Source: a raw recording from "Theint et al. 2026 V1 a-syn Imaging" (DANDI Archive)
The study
Thy1-jRGECO1a mice were injected in primary visual cortex (V1) with either alpha-synuclein pre-formed fibrils, which seed aggregates like those in Lewy body dementias, or a control solution. They were then imaged awake through a cranial window over the following months, to ask how cortical alpha-synuclein pathology affects spontaneous and visually evoked activity.

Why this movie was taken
It is one of many recordings, not chosen for what it shows. Head-fixed mouse, 6 months after injection, black screen, no visual stimulus; fibril or control treatment is not stated. Two-photon imaging of upper-layer V1; jRGECO1a brightens when neurons and their processes fire and does not report aggregates. Left: fluorescence. Right: dF/F of the same field against each pixel's 30th percentile in this clip, 0% (black) to +60% (white); faint flickering grain is photon noise. Clip 0 to 59.6 s, 150 frames about 0.4 s apart, each averaging 4 raw frames (10 Hz); an excerpt of raw frames 1275-1874 of 3000. Pixels 1.1 µm. Rigidly aligned and smoothed; motion in depth and bleaching uncorrected; may be rotated or mirrored.

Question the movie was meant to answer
Is there spontaneous activity in this field without visual stimulation, and if so where, when and how strong?

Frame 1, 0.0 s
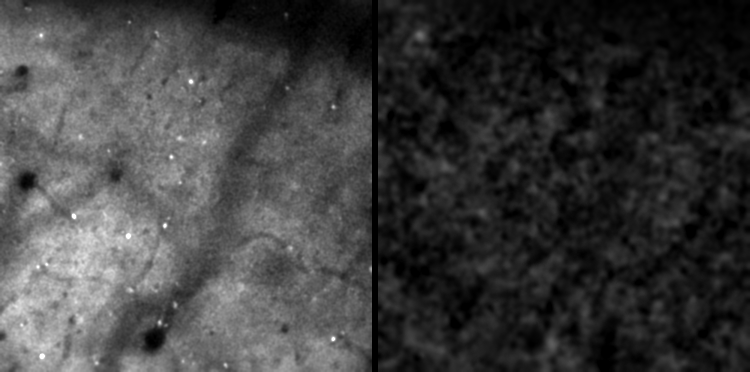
The cortical network is weakly and diffusely active or simply above its quietest level in this first frame, with no cell standing out. dF/F is low and mottled, the neuropil averaging about 6% above each pixel's 30th-percentile baseline, against which a faint positive grain is expected even at rest. One slightly raised spot sits on a bright punctum near the field's edge; a single frame cannot separate activity there from noise or slight movement.

The tissue is upper-layer V1 of an awake mouse. Thy1 drives jRGECO1a mainly in pyramidal neurons (PMC6181368), and calcium entering through voltage-gated channels during spikes, or through synaptic and dendritic channels, brightens it. Most of the signal here comes from dense neuropil, probably apical dendrites and axons, since few somata can be picked out. Vessels carry no indicator: the round dark holes are probably penetrating vessels in cross-section, the thin dark lines capillaries, and the broad dark band the shadow of a pial vessel above. The sparse bright puncta may be indicator trapped in lysosomes, as described for jRGECO1a (PMC4846379), or autofluorescent lipofuscin, and cannot be read as aggregates.

With a black screen, any activity must arise internally, from recurrent cortical, thalamic or arousal-related input. In mouse V1, stimulus-independent neuropil fluctuations can be coherent across the cortical surface (PMC5519560), while single neurons fire sparsely. The clip tests which occurs here.

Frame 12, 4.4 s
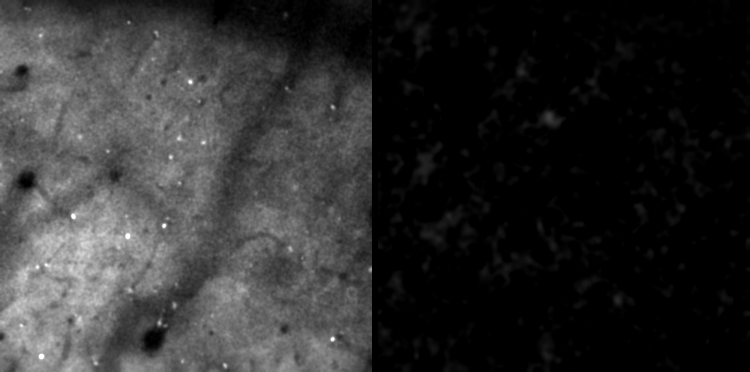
Spontaneous activity appears as a brief rise in the neuropil, followed by one neuron firing. From 0.8 to 2.4 s, dF/F climbs beside the pial-vessel shadow. Neighbouring patches stand out from a broader haze, below the +60% ceiling, then fade over about 2 s. One is still faintly visible at 4.4 s, which argues against photon noise. The haze spans a few tens of micrometres, wider than a typical soma, so it probably includes dendritic tufts or co-active processes, although its brightest part is crescent-shaped and could be one soma. A separate patch across the shadow is the strongest signal at 1.6–2.0 s, nearly 40% above its baseline, and weaker by 2.4 s, so the activity is local as well as diffuse.

As this fades, a soma-sized ring appears between the shadow and the arched vessel. It is absent at 2.8 s, about 24% above baseline at 3.2 s and 32% at 3.6 s, then largely gone by 4.4 s. A ring is expected when calcium brightens cytosolic jRGECO1a around a dimmer nucleus, so this is a neuron firing a short burst.

By 4.4 s nearly the whole field has dropped below baseline. Vessel contrast does not change, so a shared fall in neuropil calcium is more likely than a shift in focus.

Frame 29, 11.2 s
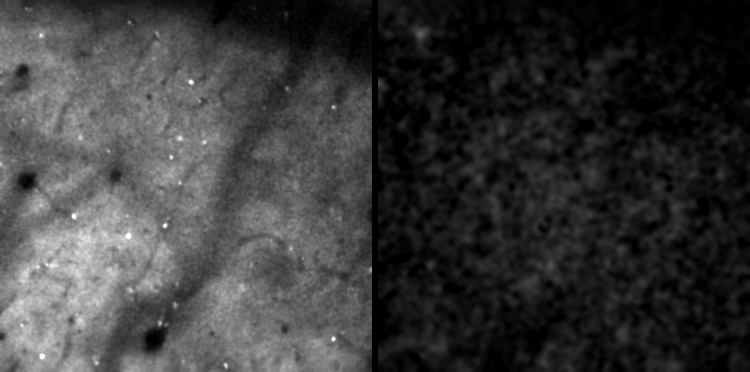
A single neuron now fires strongly enough to stand out from the neuropil. It is the ring-shaped cell between the pial-vessel shadow and the arched vessel that was active at 3.6 s. It is at baseline at 8.0 s, jumps to about 46% above it at 8.4 s and peaks near 55% at 8.8 s, the strongest soma signal so far. It then stays near 30% through 9.6 s, is weaker at 10.0 s and is gone by 11.2 s. In layer 2/3 of V1 in Thy1-jRGECO1a mice, fluorescence after a response halves in about 0.11–0.18 s (PMC6181368, under anaesthesia), so a decline lasting over a second suggests that the neuron kept spiking at a falling rate rather than firing once.

As this cell fades, a smaller spot appears tens of micrometres away. The neuropil patch seen at 4.4 s is faint at 8.8 s and stronger at 10.0 s, so the same processes probably reactivate. These signals are not simultaneous, arguing against one synchronous event.

The neuropil also wavers by a few per cent, ending diffusely raised, which shared input could produce; the late spot over a punctum is suspect.

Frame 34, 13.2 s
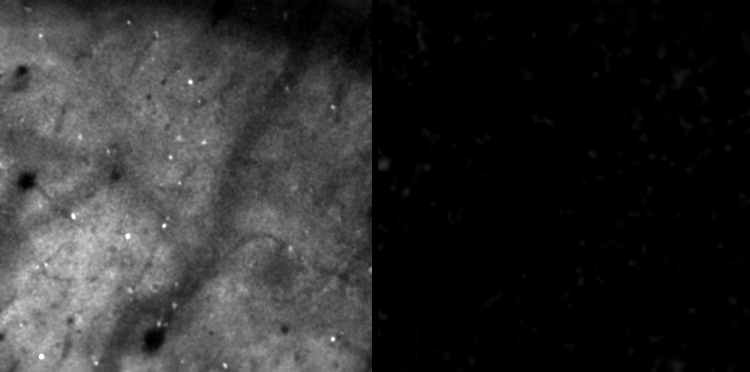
Two neurons now fire in turn while the surrounding neuropil stays weak, so the spontaneous activity remains sparse. The neuron between the pial-vessel shadow and the arched vessel is silent at 11.2 s, active at 11.6 s, strongest at 12.0 s (about 41% above baseline) and nearly back to baseline by 12.8 s. Its ring lies at the same place as at 3.6 and 8.8 s, so one excitable cell fires repeatedly.

As it fades, a brighter site appears at the field's edge, near a penetrating vessel, at 12.8 s, about 49% above baseline. Its rounded outline is soma-sized and partly cut off by the border, so it is probably another neuron. It falls to a faint trace within 0.4 s. That is fast but ordinary for this indicator in Thy1-jRGECO1a mice (PMC6181368), and the adjacent vessel keeps its place and outline, so a brief spike burst explains it without movement.

At 13.2 s nearly the whole field falls about 4% below baseline. Because capillary contrast stays the same, this probably reflects less neuropil calcium more than a change of focus, though a low frame cannot prove silence.

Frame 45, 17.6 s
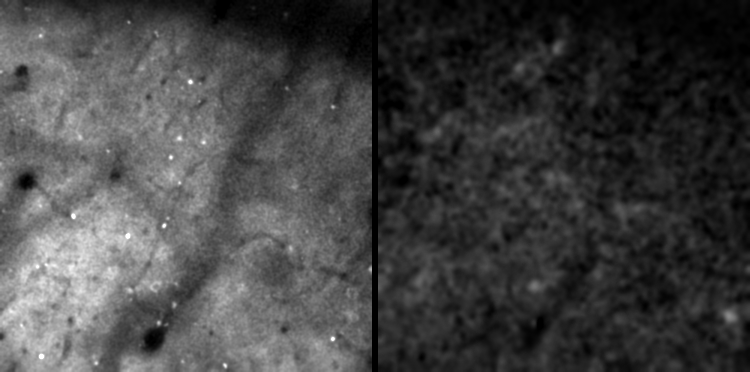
Spontaneous activity continues as scattered, brief events, followed by a field-wide rise. A neuron beside the vessel shadow, near the large penetrating vessel, is weakly active at 14.8 s, quiet by 16.8 s and active again at 17.6 s. The soma-sized ring at this spot in fluorescence fits two separate, probably short, spike bursts. Between them, a neuropil patch across the field rises at 15.2 s and weakens by 16.8 s, and the neuron between the shadow and the arched vessel, already active at 3.6, 8.8 and 12.0 s, fires again at 16.8 s, about 29% above baseline, and subsides by 17.6 s. Near the opposite border, a compact cell rises at 16.8 s, dips, and reaches about 31% at 17.6 s. Different cells thus largely take turns rather than firing together.

At 17.6 s the neuropil brightens by about 9% almost everywhere within 0.4 s, including the tissue around the large penetrating vessel. Vessel contrast is unchanged and the rise is nearly uniform, which fits shared recurrent or arousal-related input better than a focal shift, although no behaviour is recorded.

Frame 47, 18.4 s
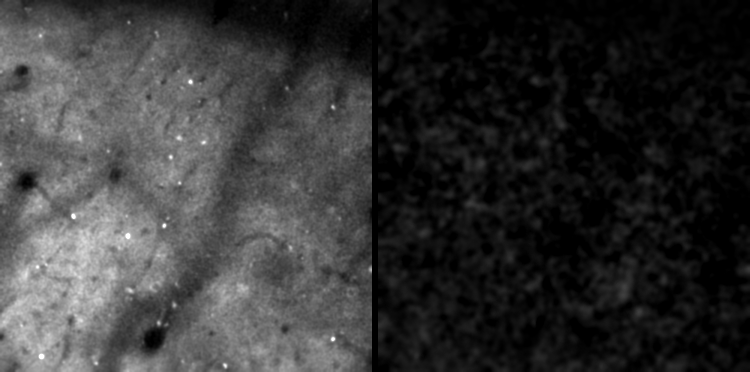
The neuropil signal falls back across the field in two steps, from about 9% above baseline at 17.6 s to 5% at 18.0 s and 2% at 18.4 s, so it returns toward baseline without reaching the lows seen at 4.4 or 13.2 s. The stepwise fall fits calcium clearing from processes after a brief shared activation. Capillaries do not become measurably sharper, so a change in depth is not needed. The neuron near the penetrating vessel loses about half its signal by 18.0 s and nears its surroundings by 18.4 s, a rate that jRGECO1a can follow.

Near the opposite border, the active spot at 18.0 s sits on a soma-sized ring about 25 µm from the cell that peaked at 17.6 s. These are two neighbouring neurons active in turn, since both places can be seen at once and one dims as the other brightens. Both are quiet by 18.4 s. Only a faint neuropil patch beyond the arched vessel remains slightly raised, too weak to call a clear event.

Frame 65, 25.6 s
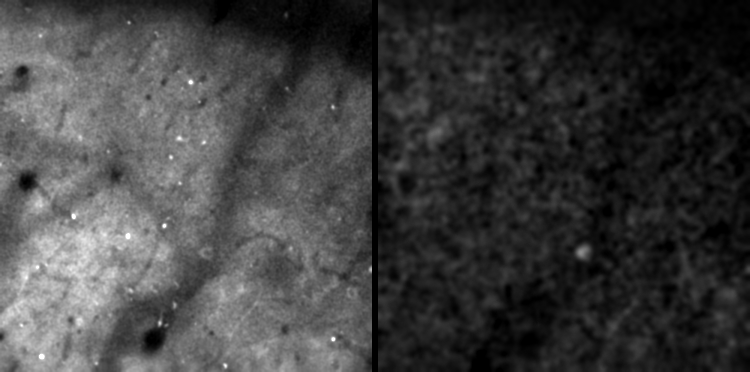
Individual neurons fire in turn while the wider neuropil sinks and recovers. The neuron between the pial-vessel shadow and the arched vessel is weakly raised at 18.8–19.6 s, quiet or nearly so from 20.8 to 24.8 s, then active at 25.2 s and about 34% above baseline at 25.6 s, with its usual ring. Between these bursts, the border neuron that fired at 18.0 s is active at 21.6 and 22.8 s and brightest at 23.2 s, then drops by 23.6 s while the field stays steady. The patch across the shadow seen at 1.6 s rises at 22.8 s, and a site between the upper penetrating vessel and the shadow, also active at 1.6 s, rises at 23.2 s and fades over 0.8 s. Sites thus reactivate one after another. A small site near the arched vessel is weakly raised at 21.6 and 24.4 s, probably a process or an out-of-focus soma.

The neuropil fluctuates by several per cent, with lows at 19.2, 20.8 and 22.0 s. It recovers to about 4% above baseline by 21.2 s and, after falling again, by 23.2 s, reaching 7% at 25.6 s. Shared network drive could do this. The border cell's ring remains discernible at 20.8 s with little dF/F, so baseline indicator alone makes it visible.

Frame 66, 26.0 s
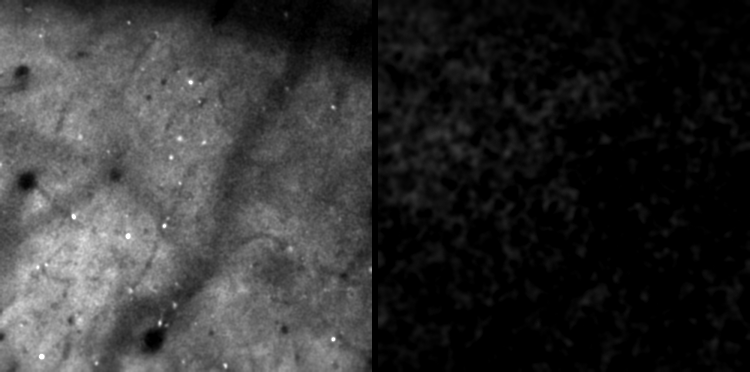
The neuron between the vessel shadow and the arched vessel loses nearly all its excess signal within 0.4 s as its burst ends. About a fifth of its rise above the surroundings remains, which corresponds to a half-decay near 0.15 s, within the 0.11–0.18 s range reported for V1 neurons of Thy1-jRGECO1a mice (PMC6181368). Calcium clearance after a short spike burst therefore explains the fall without the cell leaving the focal plane. The ring of the neuron near the opposite border is still present, as expected if the plane is unchanged, and capillary contrast does not increase.

The neuropil falls at the same time, from about 7% above baseline to baseline on average, but unevenly. Beyond the shadow, most neuropil sits slightly below baseline, while a weak haze of about 5% persists on the other side, around the upper penetrating vessels; the brighter patch there has also faded. Locally sustained activity is a plausible reason for this gradient, and a slight tilt cannot be excluded. No behaviour is recorded here, so whether the mouse moved is unknown, and one dark frame does not show network silence.

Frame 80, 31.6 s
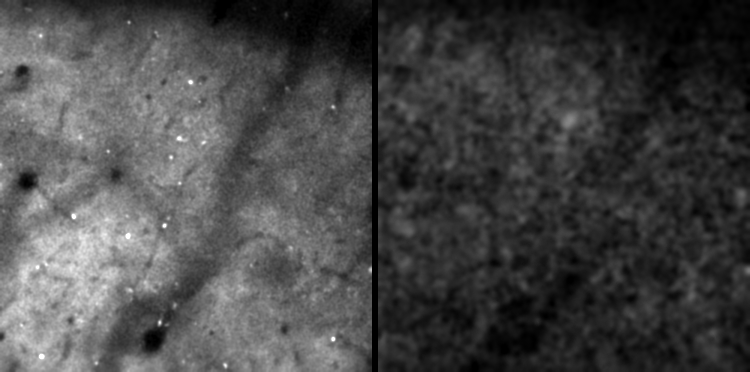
The cortex stays mostly quiet for several seconds, then its neuropil brightens across the field. From 26.8 to 28.8 s no soma-sized event appears; a small spot at 26.8 s is gone by 28.0 s and is not convincing firing. The neuropil then climbs gradually, to about 4% above baseline by 29.6 s and 6% at 31.2 s, and reaches 10% at 31.6 s. During the climb, a compact site among the penetrating vessels flashes at 30.4 s, about 25% above baseline, probably a small group of processes or a soma slightly out of focus.

Within the 31.6 s rise, one soma-sized site activates among the puncta beside the pial-vessel shadow. It shows a ring in fluorescence, as it did faintly at 23.6 s, so it is probably a neuron that fires repeatedly.

The neuropil around the large penetrating vessel rises too, by about 6%, less than elsewhere. Vessel contrast does not change, so the slow build-up followed by a faster rise fits increasing shared recurrent or arousal-related input better than a return to an earlier focal depth, though small depth movements cannot be excluded.

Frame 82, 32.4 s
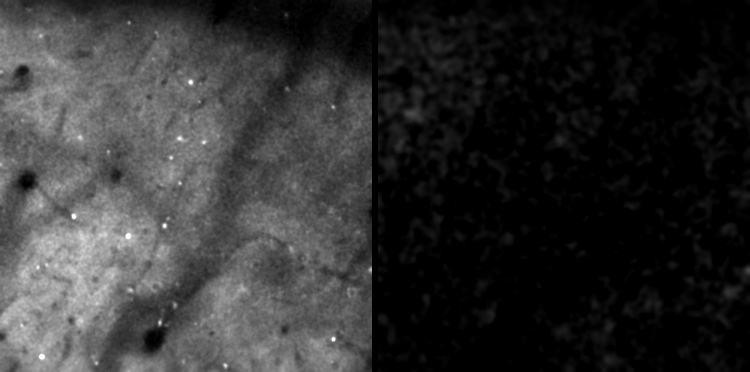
The neuropil rise ends within about 0.8 s: it weakens slightly by 32.0 s, from 10% to 8% above baseline, then falls to about baseline across most of the field by 32.4 s. A one-step fall of this size is within the reach of jRGECO1a in Thy1 lines, where the signal halves in under 0.2 s (PMC6181368), and neither the arched vessel nor the capillaries measurably sharpen. The end of a brief shared activation is therefore the likelier reading. Weak haze survives near the upper penetrating vessel and toward the opposite border, which fits some remaining local activity.

The neuron active at 31.6 s is already quiet at 32.0 s, consistent with a very short burst. A different spot appears on a stable punctum nearby and is not reliable evidence of firing. At 32.0 s the neuron between the shadow and the arched vessel, last active at 25.6 s, fires again with its usual ring, about 30% above baseline, and is back to baseline by 32.4 s. The border neuron's ring is discernible at 32.4 s with little dF/F, so it shows no clear burst.

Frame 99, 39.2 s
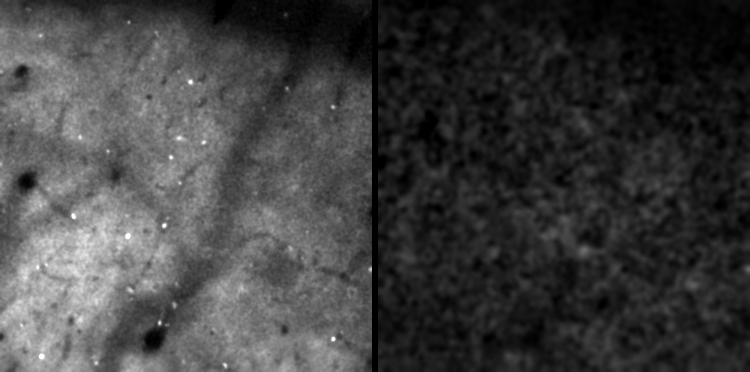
Two neurons fire strongly in turn while the neuropil around them stays low. The neuron near the opposite border flashes at 32.8 s, about 33% above baseline, and is almost back by 33.2 s. At 34.0 s it fires again, about 55% above baseline and close to the dF/F ceiling, the strongest soma peak so far. It halves by 34.4 s and is near baseline by 34.8 s. The surrounding field changes by only 1–2% across these steps, so the fast falls are calcium clearance rather than movement, and they match the rapid decay of jRGECO1a in Thy1 lines (PMC6181368).

As this cell quiets, the neuron between the pial-vessel shadow and the arched vessel becomes active. Its ring is clear from 34.8 s and strongest at 35.6 s, about 34% above baseline, so it probably keeps spiking for about a second. At 36.0 s it is only a faint remnant as the neuropil drops below baseline. It fires again at 38.8 and 39.2 s, about 26–29%, with the ring visible once more.

The neuropil dips to about 4% below baseline at 36.0 and 38.0 s, then rises broadly to 7% above it by 39.2 s, around the penetrating vessels as well. Shared network input could drive this rise.

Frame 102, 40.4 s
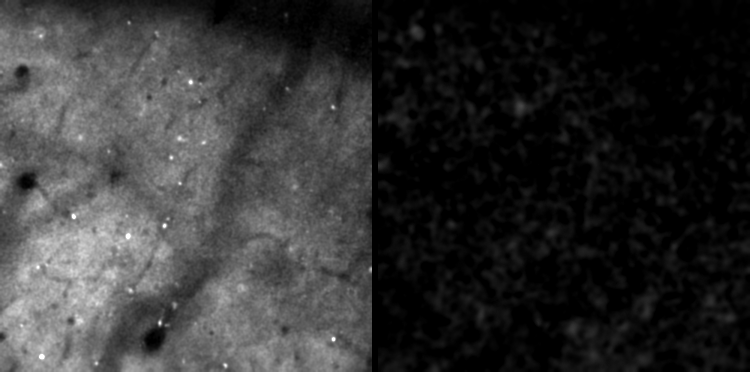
A neuron between the upper penetrating vessel and the pial-vessel shadow probably fires a brief spike burst as the earlier active cell falls silent. It is indistinct at 39.2 s, clearest at 39.6 s (about 27% above baseline), weaker at 40.0 s and faint at 40.4 s. A partial soma-sized ring supports a cell body, at the same place as the signals at 1.6 and 23.2 s, so part of those earlier patches was probably this cell. Its steady decline while the surrounding signal swings up and down shows a local calcium signal, with some continued spiking because it outlasts the indicator's own decay. The ring neuron near the arched vessel ends its 38.8–39.2 s burst by 39.6 s.

The neuropil falls to about 2% above baseline at 39.6 s, recovers to 7% at 40.0 s, then drops almost everywhere by 40.4 s. Capillary contrast stays the same through these reversals, and jRGECO1a in Thy1 lines is fast enough to follow them, so brief shared activations are plausible, though small tissue motion cannot be excluded. The late spot near the upper penetrating vessel lies close to a punctum and is not convincing firing.

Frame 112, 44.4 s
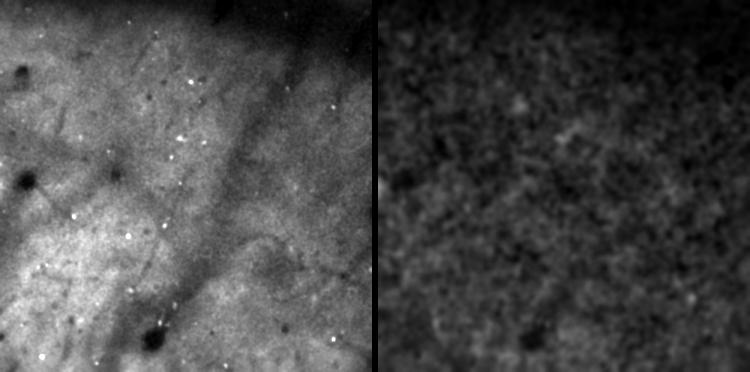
The cortex passes through another quiet stretch before its neuropil brightens broadly by 44.4 s. Nearly all processes sit about 4% below baseline from 40.8 to 41.6 s. The neuropil recovers only faintly and patchily from 42.4 to 43.6 s, then rises to about 11% above baseline across most of the field within 0.8 s, still well below the +60% ceiling. No convincing soma-sized burst appears during the low phase.

Shared recurrent or arousal-related input could lift the neuropil this way. The arched vessel and the capillaries keep the same contrast as the signal rises, so refocusing is not the likely cause. Tissue around the large penetrating vessel takes part and rises most, by nearly 20%, so the drive or the density of active processes is probably uneven across the field.

At 44.4 s, the neuron that faded at 40.4 s is raised again at the same place, about 10% above its surroundings, probably a second, weaker burst. A neighbouring bright patch overlies stable puncta that brighten too, so it is not reliable evidence of firing.

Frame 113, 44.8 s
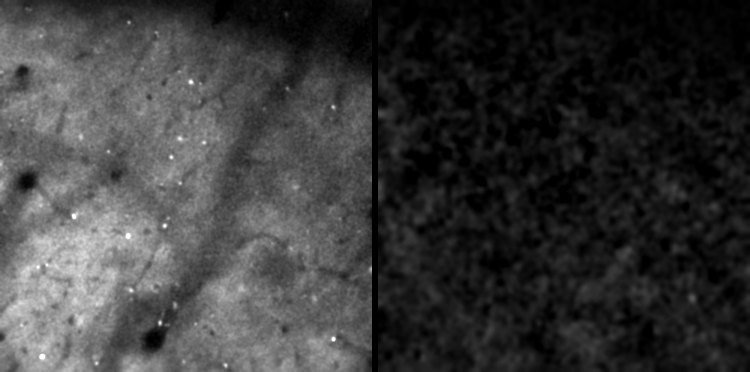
The neuropil loses more than half of its broad rise within one 0.4 s step, from about 11% to 4% above baseline, and a remnant persists. Fast removal of calcium with a small tail is what jRGECO1a should show after a brief shared activation in Thy1 lines, where it halves in under 0.2 s (PMC6181368). The arched vessel and fine capillaries show no change beyond their usual frame-to-frame variation, and the pattern of other fine detail shifts no more than in steady frames, so a depth change is not needed. The punctum cluster that brightened at 44.4 s dims, together with the processes around it.

The neuron that reactivated at 44.4 s also disappears into its surroundings, faster than its decline from 39.6 to 40.4 s. A shorter or weaker burst explains this, though one raised frame remains modest evidence of firing. Faint haze persists around the arched vessel and the large penetrating vessel, and a small site beyond the arched vessel stays weakly raised; continuing local activity could explain both. No new soma-sized event appears.

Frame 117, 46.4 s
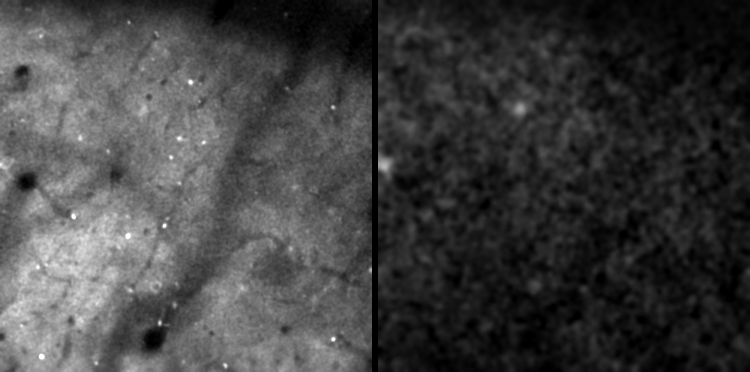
Two neurons activate while the neuropil stays weak, so the network shows sparse activity again after the frames at 44.8 and 45.2 s. Between the upper penetrating vessels and the pial-vessel shadow, a compact site is quiet at 45.6 s, bright at 46.0 s (about 41% above baseline) and, relative to its surroundings, roughly halved by 46.4 s. It dims while the surrounding neuropil rises slightly, so calcium clearing after a short spike burst explains it better than a field-wide shift. It is the same place that was active at 39.6 s, so it is probably the same neuron, although fluorescence shows a slightly elongated spot here and a thick dendrite is possible.

At the field's edge, the cell near a penetrating vessel that flashed at 12.8 s starts faintly at 45.6 s and stays more than 30% above baseline at 46.0 and 46.4 s, probably firing for longer this time. The border cuts it off, but the tissue moves sideways by well under a micrometre, too little to create it.

By 46.4 s the ring-shaped neuron near the large penetrating vessel is faintly raised, and the neuropil recovers to about 7% above baseline. This mild rise could be shared input.

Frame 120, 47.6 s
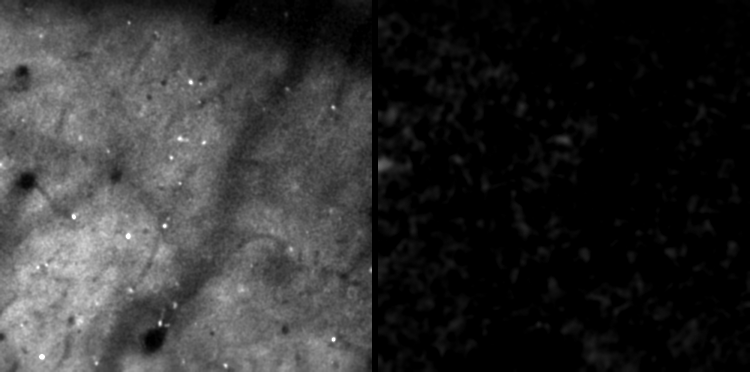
Sparse local activity continues until it and the neuropil fall together at 47.6 s. The compact site that was fading at 46.4 s no longer stands out at 46.8 s although the surrounding neuropil stays raised, which supports calcium clearance after a brief burst; it is weakly raised again at 47.2 s. The edge neuron stays more than 30% above baseline through 47.2 s, suggesting prolonged firing, and still shows about half of that at 47.6 s.

Beside the pial-vessel shadow, a small cluster rises at 46.8 s and weakens by 47.2 s. It includes the place where a ring appeared at 31.6 s, so a neuron may contribute with co-active processes; another part overlies a punctum and is less reliable. At 47.2 s the ring neuron between the shadow and the arched vessel fires again, about 25% above baseline, and is quiet within 0.4 s.

By 47.6 s the neuropil drops from about 8% above baseline to just below it. Capillary contrast does not change and the edge neuron remains visible through the drop, so a shared decline in calcium is more likely than a loss of focus. The border neuron's ring is visible with little dF/F, so it shows no clear burst.

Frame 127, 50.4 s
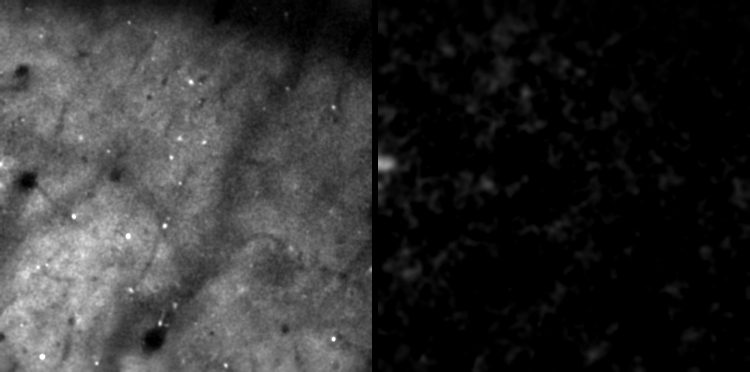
The cortex stays sparsely active, with two local signals against neuropil that twice rises and falls weakly. Haze builds mainly beyond the pial-vessel shadow by 48.4 s, collapses by 48.8 s, and returns around and beyond the shadow by 49.6 s. These swings are only a few per cent and uneven, so weak local or shared activity is as likely as slight tilt.

Beyond the arched vessel, a compact, slightly elongated site is indistinct at 49.6 s, clear at 50.0 s and only a faint trace at 50.4 s. It is probably a thick dendrite or part of a soma firing briefly, and such a fast fall is ordinary for jRGECO1a in this kind of mouse.

The edge neuron near the penetrating vessel is the strongest signal at 50.4 s, about 34% above baseline, having been near baseline at 50.0 s. It shows the same soma-like outline as at 12.8 and 46.4 s while the field as a whole is slightly below baseline. A bright punctum touches the border beside it, but that punctum is visible whether the cell is active or not. Renewed firing is therefore the best explanation, and sideways movement is too small to bring a whole soma into view.

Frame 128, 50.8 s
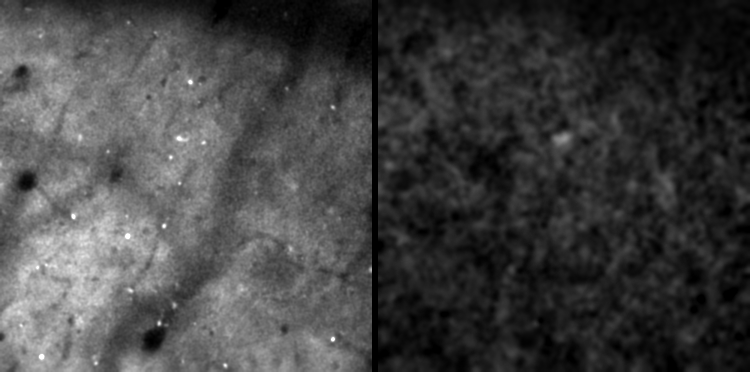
The neuropil signal rises across almost the whole field within 0.4 s, from about 2% below to 8% above baseline. The rise is nearly uniform and vessels keep their contrast, so a brief shared activation of dendrites and axons is a reasonable reading, although the tissue also slides sideways by about 0.3 µm in this step. The edge neuron, the strongest signal at 50.4 s, is already back near baseline. Its border punctum remains, so a very short burst followed by fast calcium clearance explains it better than displacement.

The brightest dF/F spot now lies on a stable punctum between the upper penetrating vessel and the pial-vessel shadow. The punctum looks elongated because tissue beside it brightens. The small displacement could contribute, but similar elongation at 32.0 and 46.8 s came without it, so a process or soma beside the punctum may also be active. Beyond the shadow, a fainter patch is raised, possibly a soma or co-active processes, but one frame cannot confirm firing.

